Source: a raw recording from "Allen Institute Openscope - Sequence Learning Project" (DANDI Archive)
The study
Head-fixed mice on a running wheel passively watch three 2 s greyscale natural movie clips (A, B, C) while two-photon microscopy images four visual cortical areas at two depths each. Random-order sessions come before and after training on the fixed sequence A-B-C. The study asks whether cortical neurons come to predict a learned sequence.

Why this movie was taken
It is one excerpt of many, not chosen for what it shows, and may be uneventful. It is a random-order session with grey screens, after 3 recorded training sessions, 20 min in. Awake female mouse 687158, 133 days old, running speed 0 throughout; primary visual cortex (V1), 261 µm deep. GCaMP6f in upper-layer excitatory neurons (Cux2-CreERT2;Camk2a-tTA;Ai93) brightens when a cell fires. Left: fluorescence, fixed contrast. Right: same field as dF/F against each pixel's median in this clip, 0% black to +42% white, with extra smoothing; flickering speckle is noise. 142 frames, about 0.42 s apart (4 raw frames averaged), 0-59.32 s; 1.18 µm per pixel. Motion-corrected by the authors, cropped and shrunk. Stimuli run back to back, changing every 2 s from 0.8 s (C already on at 0 s): A B A C B B C grey C B grey B A B B A C grey A C B B C grey C C C B B grey (last onset 58.9 s).

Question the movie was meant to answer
Which cells, if any, change in fluorescence, when, and does this relate to particular clips or grey screens?

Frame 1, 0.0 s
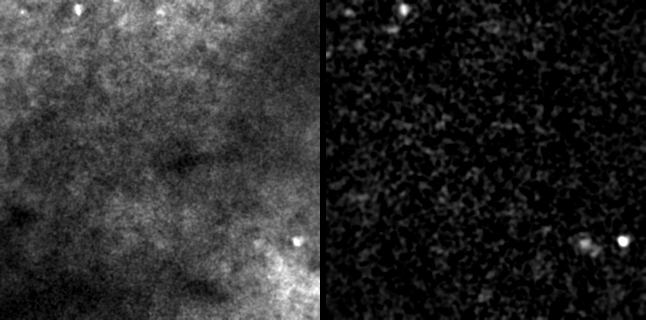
This is a living patch of mouse V1 in which upper-layer excitatory neurons carry GCaMP6f. When these cells spike, voltage-gated channels let calcium in, and the sensor brightens within tens to hundreds of milliseconds, then fades over roughly half a second to a second. The cell bodies sit in neuropil, a mesh of labelled dendrites and axons that gives the diffuse glow, and the darker patches are probably blood vessels or the shadows of vessels above. Visual input reaches these cells through thalamus and layer 4, along with local and feedback input. In V1 generally, each cell prefers particular features, so a natural clip should drive only a few. After training on A-B-C, the random order tests whether responses follow the clip itself or what came before it.

The mouse is still and clip C is on. Activity is sparse: two compact sources, one at the top edge and one near the right edge low in the field, stand well above their medians, and a weaker pair glows beside the second. Their size, about 10 µm, suits cell bodies, though thick dendrites are possible. Most of the field stays at baseline. Because calcium outlasts spiking, these cells may have fired before this frame, and one frame cannot tie them to C.

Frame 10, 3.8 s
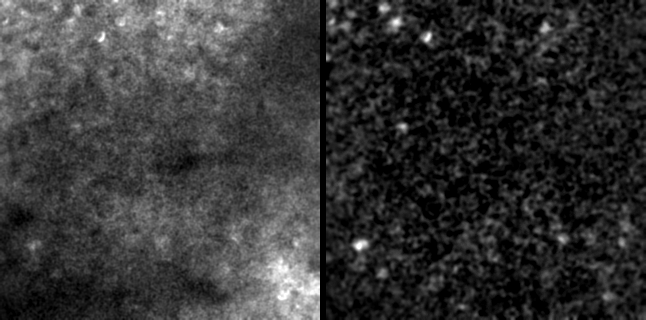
Small groups of neurons fire in turn, so the active set changes within a clip as well as between clips. The two cells lit under C fade by 0.8 s, a fall consistent with GCaMP6f decay after spiking stops. About half a second after A begins, the cell near the right edge fires again with a new one near the left edge. By 2.5 s the left-edge cell has faded, while two cells left of centre and one at the lower right are bright. This succession probably reflects features passing through different receptive fields. The right-edge cell, active late in C and again in A, is not exclusive to either clip.

During B, most A-period signals decay. By 3.8 s a lower-left cell and several near the top brighten; one forms a crescent, supporting a cell body with a sensor-poor nucleus. The slight field-wide rise could be neuropil activity or a small focus shift. One pass cannot show clip preference or prediction.

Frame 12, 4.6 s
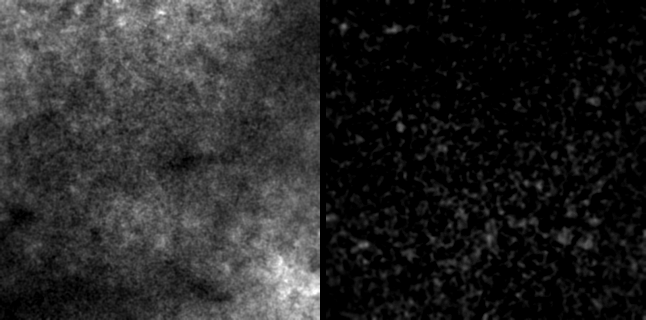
The neurons keep handing activity on during B, then fall quiet together as the clip ends. At 4.2 s the lower-left cell and the crescent-shaped cell near the top are fading. A lower-right cell, faint at 3.8 s, becomes the brightest in the field, and a cell further up on the right and two left of centre switch on. This turnover about 1.4 s into B fits different cells responding to different moments of the clip.

One frame later, with about 0.2 s of B left, nearly all of them dim and the neuropil drops by about 4%, ending below its median only near the top. Resting cell outlines keep their place, pattern and contrast, so a large depth shift is unlikely and the dimming is probably real: short bursts ended, shared input to local dendrites and axons weakened late in the clip, and calcium was cleared. In mouse V1, neuropil responses to gratings are more reliable than those of neighbouring cells (PMC5519560). A focus change too small to alter the outlines remains possible. B is still on, so a stimulus change is not the cause.

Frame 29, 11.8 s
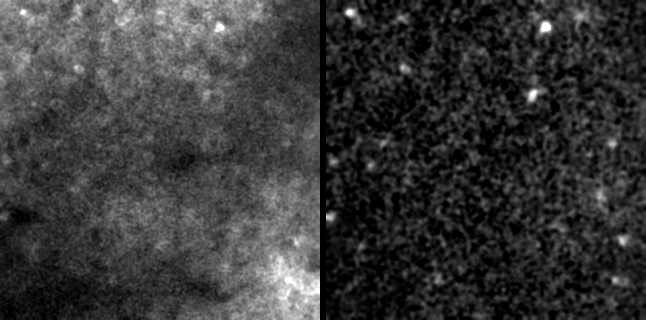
The neurons fire again in both B clips after a real lull through A and C. From 5.0 to 9.3 s only a few faint, scattered sources appear. Resting outlines keep the same pattern and contrast through the lull, so blurring does not explain it. Weak drive, or a preference for other features, is more likely, although a small focus change cannot be excluded.

At 9.7 s, 0.9 s into the first of two B clips, a cell near the top right of centre, a lower-left cell and a right-side cell level with the central gap brighten together. The top cell and the right-side cell return 0.6 to 1.0 s into the repeat, while the lower-left cell is only weak. The top and lower-left cells had also fired about 1.0 s into the first B of the recording. Those three Bs followed A, C and B, so a shared feature of B is a better explanation than the preceding item.

A left-edge cell flares late in the first B, dims around the clip change and recovers by 11.4 s, which suggests renewed firing. By 11.8 s about ten cells are active and the neuropil is about 5% above its median.

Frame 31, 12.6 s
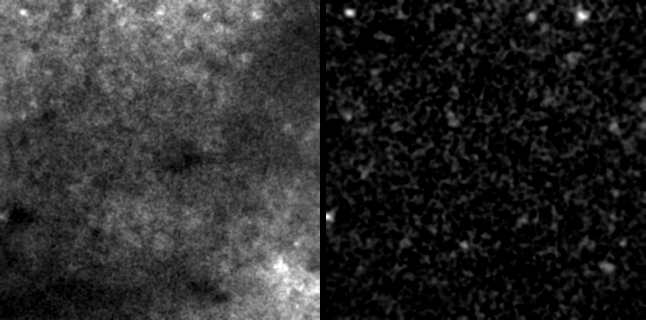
The neurons continue to hand activity on as the second B clip nears its end. The cell near the top, right of centre, and the one below it dim between 11.8 and 12.2 s, and both are near baseline by 12.6 s, consistent with a burst that has ended and calcium being cleared. Different cells glow weakly along the right side at 12.2 s, then mostly fade. By 12.6 s a cell near the upper right corner has switched on strongly, probably reflecting late features of B.

Two cells break this pattern. The upper-left cell stays bright throughout, and the left-edge cell is still bright about two seconds after its first flare, strengthening the case for renewed or sustained firing across both B clips.

The neuropil peaks at 12.2 s, about 1.4 s into B, roughly 7% above its median, and is falling but still slightly above it at 12.6 s. It rose and fell at the same phase of the first B in the recording, while resting outlines stayed clear both times, so a population drive that peaks in mid to late B is more likely than a focus change. C has not yet begun, so neither this fall nor the new flare is a response to it.

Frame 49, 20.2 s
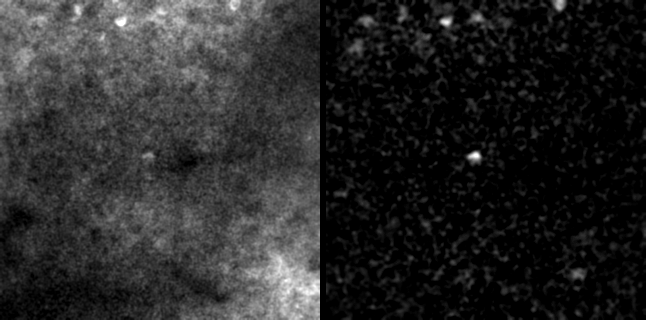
The neurons stay sparse, and grey lowers the neuropil without silencing cells. A cell near the top flares 0.7 s into C at 13.5 s; by 13.9 s only weak signals remain. The upper-left cell rises again late in C and is bright with two others on the left 0.3 s into grey, so those may carry calcium from C. A top-edge cell and a central one then switch on by 16.0 to 16.4 s, over a second after C ended, favouring spontaneous firing or a delayed response.

In the next C a neighbour and a right-side cell flare at 17.7 s; neither was evident at this phase of the previous C. A different top cell, left of centre, rises 1.7 s into C and stays active through B. During B, a cell left of centre beside the central gap fires strongly 1.0 to 1.4 s in, at a site that glowed weakly about 1.4 s into both Bs of the earlier pair. The right-side cell and top cell that marked that pair stay quiet, so responses to B vary between showings.

Neuropil hovers near its median in late C, falls 3 to 4% as grey begins and starts recovering about 1 s later. Outlines persist, so loss of visual drive is a plausible cause.

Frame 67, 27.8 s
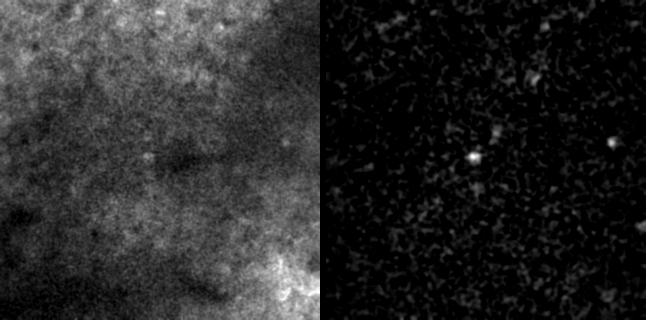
A cell just left of centre is now a good candidate for responding to clip B. It was bright 1.0 to 1.4 s into the previous B, had faded by the start of grey, and fired again 0.8 to 1.6 s into the next B and 1.0 s into the one after, but was near baseline through the intervening A. Those Bs followed C, grey and A, so its firing probably follows content in B rather than the preceding item. It also rose about 25% at 22.3 to 22.7 s, late in grey, so it is not exclusive to B. The cell active in the earlier grey was a different one, about 60 µm away.

The right-side cell level with the central gap is a second candidate. It brightens 0.5 to 1.0 s into both of these Bs, as it did in the pair at 9 to 12 s, and has been quiet in the other stimuli. It skipped the B at 18.8 s, so its responses vary. A right-edge cell was active from grey into the first of these Bs and is only weak now. A diffuse upper-right source, broader than one cell body, appears near grey's end and fades over seconds, suggesting prolonged activity in clustered cells or dendrites.

Neuropil dips in grey and again during A, while outlines stay in place, so weak drive explains the quiet better than focus.

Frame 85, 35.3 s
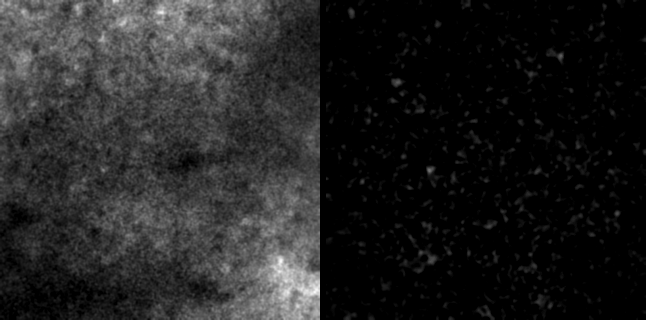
The neurons keep passing activity between small groups, and the candidate B cell left of centre proves variable in strength. It is bright 1.0 to 1.4 s into the first of two B clips, is at baseline by 29.0 s, and reaches less than half that level 1.1 to 1.5 s into the repeat. The right-side cell is also weaker in the repeat. Adaptation to the repeated clip or ordinary trial-to-trial variability could explain this.

Two cells near the top are strongly active 0.2 s after the repeat begins, probably driven by the end of the first B. A different top cell fires from 1.5 s into the repeat, as it did in late B at 20.2 s and more weakly at 24.4 s, a hint that late content in B drives it. It also flared early in C at 13.5 s, so it is not exclusive.

During A, activity appears in lower-central cells. One is still faintly bright at the start of C, and a neighbour is then active through C. Late in C, at 34.5 s, the top cell left of centre flares, at the same phase as at 18.5 s. Early grey is quiet and its neuropil dips again, but neuropil also dipped at 29.0 and 32.4 s, so the dip is not specific to grey.

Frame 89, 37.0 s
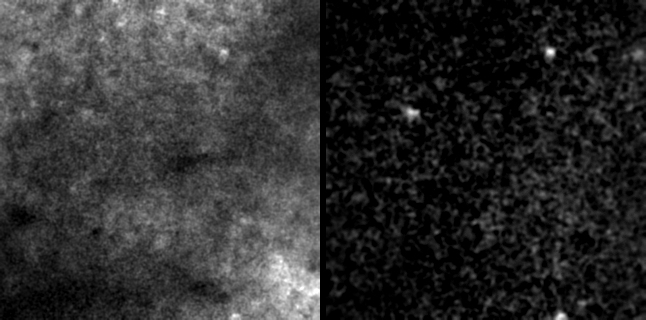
Grey again fails to silence the neurons. By 35.8 s, about 0.9 s after grey began, one cell toward the upper right and one in an upper-left pair have brightened from near baseline. The upper-right cell strengthens until 36.6 s and is still bright at 37.0 s, so it probably fired repeatedly, since one brief burst should have faded. In the upper-left pair, the lower cell leads, its neighbour overtakes it by 36.2 s, and only the neighbour stays bright. A top-edge cell flares at 36.2 s and has mostly faded by 36.6 s.

These cells start too late to be carrying calcium over from C. Spontaneous or recurrent firing is likely, although a delayed offset response or anticipation of the next clip is possible.

The neuropil rises from 36.2 s, before A begins at about 36.8 s, and slightly more on the right by 37.0 s. The central gap and resting outlines keep their shape, so this probably reflects background activity recovering late in grey rather than a focus shift. A bottom-edge cell is newly bright 0.2 s into A, too early to assign to the clip.

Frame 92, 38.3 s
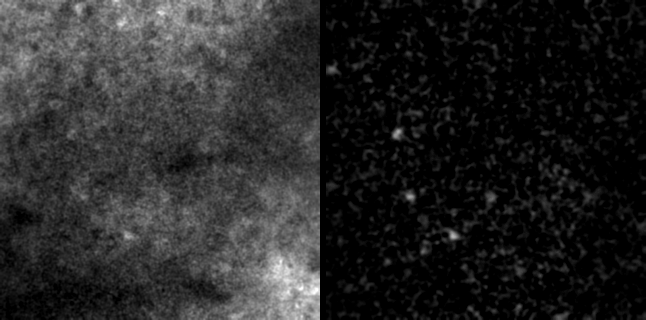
The neurons replace the activity left over from grey with a new small group as A proceeds. The upper-right cell and the upper-left neighbour dim sharply by 37.4 s, as expected if their bursts ended near A's onset and GCaMP6f decayed; only the upper-left one still glows weakly at 37.9 s. The bottom-edge cell stays bright at 37.4 s, then is nearly gone half a second later, so its flare spans the change to A and cannot be assigned to the clip.

About 1.1 s into A, weaker sources appear left of centre and in the lower centre. The left one persists at 38.3 s while another lower-central cell brightens, along with a cell at mid-left that is the lower member of the earlier pair. The left source had also glowed 1.3 s into the first A, but not in the others, so any tie to A is weak. The lower-central cells are at least 30 µm from those active in the previous A, so they are different cells and show no shared response.

The neuropil falls well before C begins, while resting outlines near the top stay clear, so defocus alone is unlikely.

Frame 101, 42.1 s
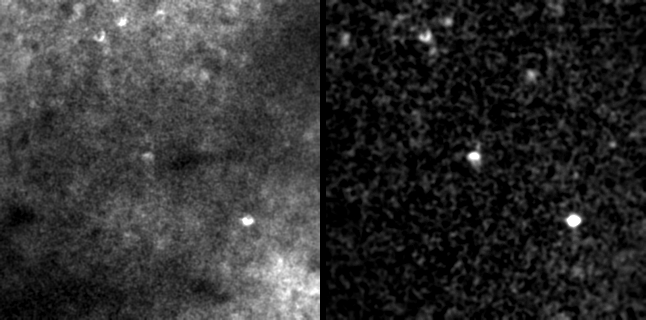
The case for content-driven responses to B grows stronger here. The candidate B cell left of centre fires strongly 0.9 to 1.3 s into B, and the right-side cell level with the central gap flares at 0.9 s, the phase at which each has fired in several earlier Bs. This B follows C, while earlier ones followed grey, A, C or B, so B's content is a better explanation than the preceding item. A lower-right neuron is by far the brightest in the field over the same interval, but it was silent in earlier Bs; the lower-right cell in the first B lay about 24 µm away. The candidate also rose by about 20% from 1.2 to 1.6 s into C and then faded, so it prefers B at most.

Near the top, two adjacent sources are active by 39.5 s, in C. The upper one, the cell that flared late in C at 18.5 and 34.5 s, does so again at 40.4 s, peaks around B's onset and is still a bright crescent at 42.1 s, so it probably fired repeatedly across both clips.

Just before C began, the late-A cells and neuropil dimmed, then recovered by 39.5 s. Outlines keep their pattern, so fading drive late in A is a likelier cause than a depth shift.

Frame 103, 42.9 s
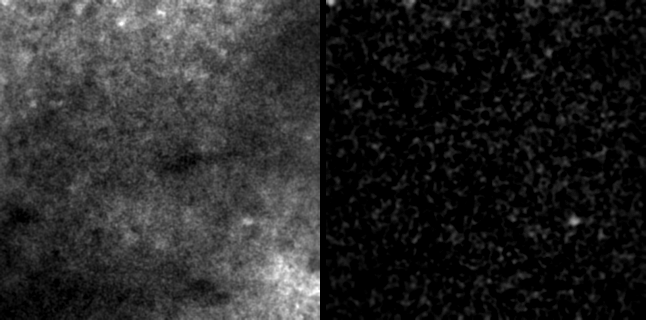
The burst of firing late in the first B dies away, and the repeat starts with few cells active. The lower-right neuron steps down from its very bright flare at 42.1 s to a weak remnant at 42.9 s, a gradual fall that fits GCaMP6f decay after spiking stopped. The candidate B cell fades faster and reaches baseline. The crescent-shaped cell near the top is dark by 42.5 s, while its upper neighbour and a different upper-right cell are bright about 1.7 s into B, probably driven by late features of the clip. That neighbour was also active late in the Bs at 20.2 and 30.3 s.

By 42.9 s these flares are gone too, and the neuropil has fallen from about 4% above its median to near it. The repeat has only just begun, so this quiet cannot be read as adaptation to it. A fall from a mid-clip peak also came at the end of B at 4.6 and 12.6 s, so it probably follows the clip's own changing drive. Resting outlines match their usual pattern at 42.9 s, which argues against a depth shift.

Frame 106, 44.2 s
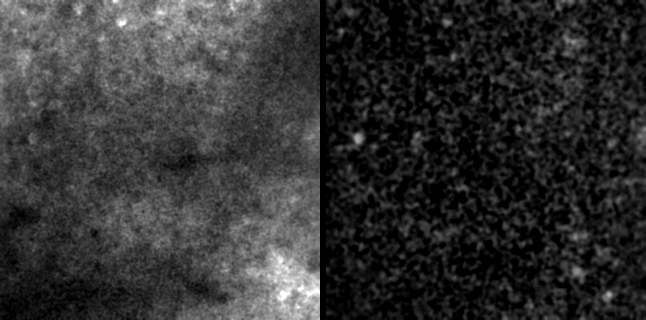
The neurons respond to the repeat of B with a partly different group from its first showing, so responses to B are selective but variable. About 1.0 to 1.4 s into the repeat, when the lower-right neuron was brightest last time, its flare does not return: it only glows weakly at 43.8 s and is near baseline by 44.2 s. The candidate B cell also stays near baseline. It weakened in the earlier repeat at 30.3 s too, so adaptation is plausible, but trial-to-trial variability remains possible.

Two other cells do recur. The crescent cell near the top, active across C and the first B, peaks 0.5 s into the repeat, its ring supporting a cell body with a sensor-poor nucleus, then fades within about a second. The right-side cell level with the central gap peaks next, 1.0 s in, close to its phase in the first showing and in most earlier Bs, so adaptation does not affect all B-responsive cells equally. A mid-left cell follows, while a cell near the lower-right corner glows from 43.8 s. Neuropil rises by 44.2 s, mainly at the upper right, as it did 1.3 s into the first showing, so the missing flares do not reflect general quiet.

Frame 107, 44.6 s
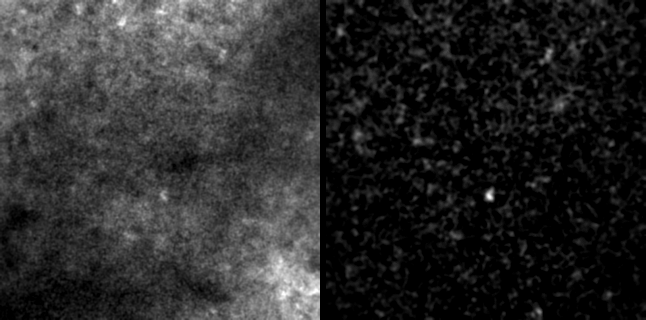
The neurons hand activity on once more as the repeat of B ends, and one cell just below the central dark gap fires strongly. It goes from background at 44.2 s to the brightest source in the field at 44.6 s, about 0.2 s before C begins. This fits a short burst, but it cannot be a response to C. It lies about 50 µm from the candidate B cell, so it is a different neuron, and it was quiet late in earlier Bs, which gives little support for late content in B driving it.

The mid-left cell that was brightest at 44.2 s falls to a weak glow, and the lower-right sources nearly vanish, as expected if spiking stopped and calcium is clearing. A bottom-edge source and two on the upper right glow weakly.

The neuropil falls from its mid-clip peak, most clearly at the lower right, while resting cells near the top stay visible, so a large depth shift is unlikely. This adds to the earlier falls at the end of B, and probably reflects less shared drive as the clip ends.

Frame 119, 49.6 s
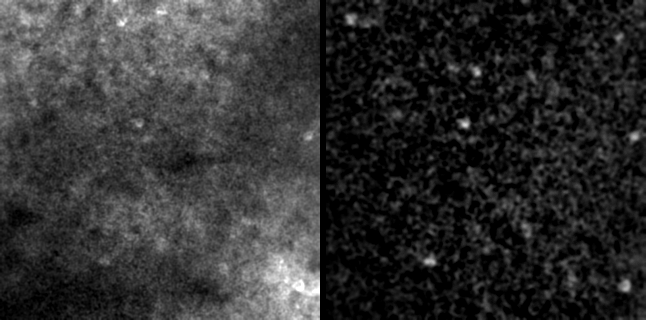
Grey now contains the strongest activity so far. Soon after C begins, the cell below the central gap is still bright and an elongated upper-right source strengthens, perhaps two neighbouring cells; both have dimmed by 1.4 s into C. The top cell left of centre flares 1.9 s into C, as it did late in the C clips at 18.5, 34.5 and 40.4 s. A mid-left cell flares 0.3 s into grey, possibly from late C, then decays.

Between 47.5 and 48.0 s, 0.7 to 1.1 s into grey, three cells left of centre, two of them adjacent, rise from baseline to 70 to 90% dF/F within a single frame, with weaker cells around them. They start too late to be calcium left from C. Such large, near-synchronous transients suggest bursts from shared or recurrent input, although a delayed offset response, an eye movement or anticipation remains possible.

By about C's onset the uppermost cell has nearly faded, while the upper member of the pair brightens a second time, so it probably fired again. It has fallen to about a quarter of its peak 0.8 s into C. Right-edge and lower-right cells then appear, possibly driven by C, but a lower-left cell was already active in grey.

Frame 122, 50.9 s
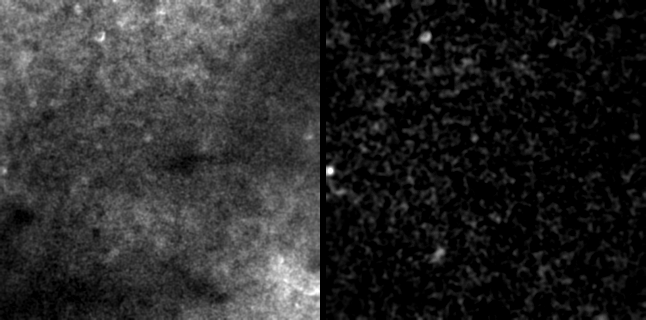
The neurons finish this C with another quick handover. The last cell from the grey burst, left of centre, still glows 1.2 s into C at about a quarter of its peak and is weaker 0.4 s later, consistent with its firing ending and calcium clearing. An upper-right corner cell flares for a single frame. Then the crescent cell near the top, left of centre, switches on from baseline at 50.5 s, 1.7 s into C, and is still active at 50.9 s. It has now flared 1.6 to 1.9 s into each of the last five C clips, though those clips followed grey, A or B, so late content in C probably drives it. It has also fired in B and grey, so it is not exclusive to C, and it did not fire in the first three Cs.

The left-edge cell is brightest at 50.9 s; it was also active late in the previous C. A lower-left cell has reappeared, slightly displaced from the earlier one, so probably a neighbour. The second C is only just starting, so neither can be a response to it.

The left- and right-edge cells brighten in alternate frames. In-plane movement is too small to explain this, so repeated short bursts are likelier. Neuropil falls from a late-C peak at the clip change, mostly on the right.

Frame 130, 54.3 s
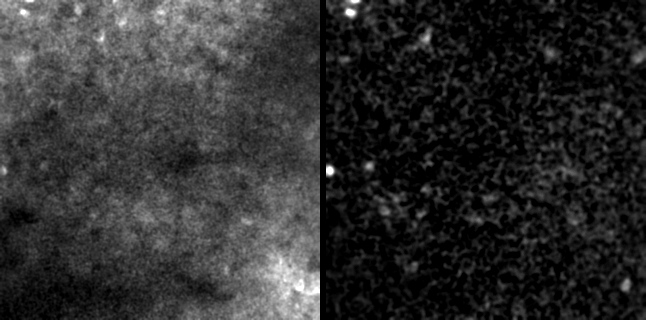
A neuron near the top, left of centre, now fires through a whole clip, after starting late in the first of three C clips. It strengthens by 51.3 s and stays very bright through the second C and 1.0 s into the third. One burst would have faded, so prolonged or repeated firing is likely. Late C content may start it, as in earlier Cs, but cannot alone explain the persistence; sustained recurrent input is one possibility. The left-edge cell, also active late in the previous C, stays bright beside it.

Two left-side cells, one higher and one below the left-edge cell, peak around the change from second to third C and then fade. Their rise predates the third C, so its onset did not trigger them. A lower-right cell flares 0.5 to 1.0 s into the third C, close to its phase in the C at 49.2 to 49.6 s, and falls to a weak remnant by 54.3 s, as the top cell also dims. Two adjacent upper-left corner cells are bright then, so general defocus is unlikely.

The three showings of C have thus shared a few cells while most of the active set changed. Neuropil rises just after the third C begins, so falls do not mark every clip change.

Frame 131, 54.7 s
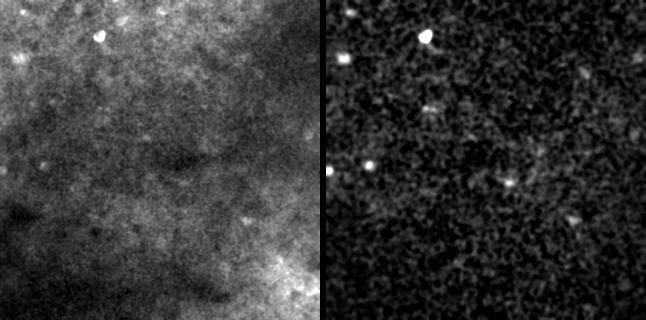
The neuron near the top, left of centre, has not finished firing. It returns from a weak remnant at 54.3 s to the strongest source in the field, its whole body filled. A faint, short tail points toward the site of the lower source that was active with it at 39.5 s, so the tail is probably a neighbouring cell rather than a dendrite. A renewed burst is likely, since no in-plane movement accompanies the dip at 54.3 s and resting outlines stay sharp.

Around it, activity turns over as the third C ends. The two upper-left corner cells and the lower-right remnant weaken, while the cell just below that corner, which peaked around the start of this C, brightens sharply again. A mid-left cell, already faintly active, strengthens, and a small source appears just below the central dark gap. It lies about 29 µm from the cell that fired late in the second B at 44.6 s, so it is a different neuron.

B is due about now, so these rises probably reflect late C or ongoing activity, although frame averaging could include B's first moments.

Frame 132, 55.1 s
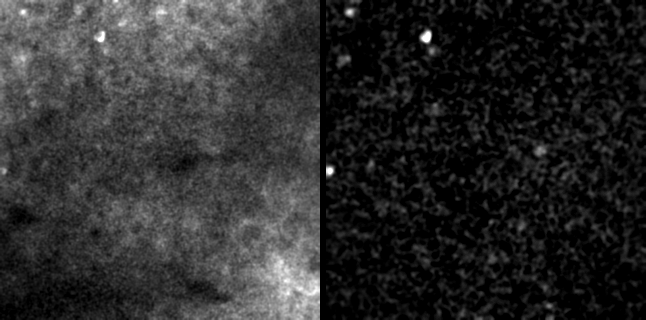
The neurons that flared at the end of the third C fall quiet together as B begins. The cell below the upper-left corner and the mid-left cell drop to faint glows within 0.4 s, and the source below the central gap disappears, as expected if short bursts ended and calcium is clearing. B is only about 0.2 s old, too early to treat this quiet as its effect.

The neuron near the top, left of centre, stays very bright, so its firing or its calcium has outlasted the C showings. Its filled body is now a crescent, which probably means falling calcium revealing the sensor-poor nucleus. The tail beside it is now a separate round spot at the site of the source active from 39.5 s, which supports a neighbouring cell. The left-edge cell also persists, and the small upper-left corner cell strengthens slightly.

Neuropil falls from a late-C peak, while resting outlines near the top and lower right stay clear. A late rise and a fall at the clip's end also marked the C at 50.5 to 50.9 s, so changing drive explains the fall better than a depth shift.

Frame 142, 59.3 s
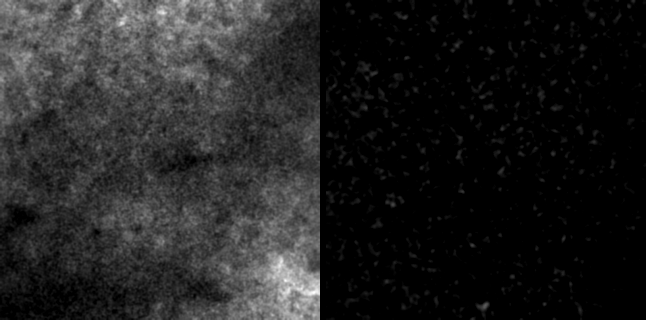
The candidate B neuron just left of centre fires again, supporting a drive from B's content. It is very bright 1.1 to 1.5 s into B, after C, and decays within about half a second. The repeat gives only a weak glow at 1.2 s. Strong first showing and weak repeat was also the pattern in the two previous B pairs, but in the first pair it was equally weak in both, so adaptation is only one possibility.

The right-side cell level with the central gap does the opposite: it is nearly silent in the first B and gives its strongest response 0.7 to 1.2 s into the repeat. It has been active in most Bs and near baseline in every other stimulus, so it is at least as good a B candidate. Repetition alone did not suppress it.

The long-firing top neuron fades by 56.4 s, while the top cell seen late in several Bs flares late in the first B again.

Neuropil rises toward mid B and falls at the end of both showings, and is about 3% below its median 0.4 s into grey. The upper-left corner cell has simply finished firing by then, and resting outlines keep their pattern, so lower drive under grey is a likelier cause than a depth shift. Grey did not silence cells earlier, so this quiet may be brief.

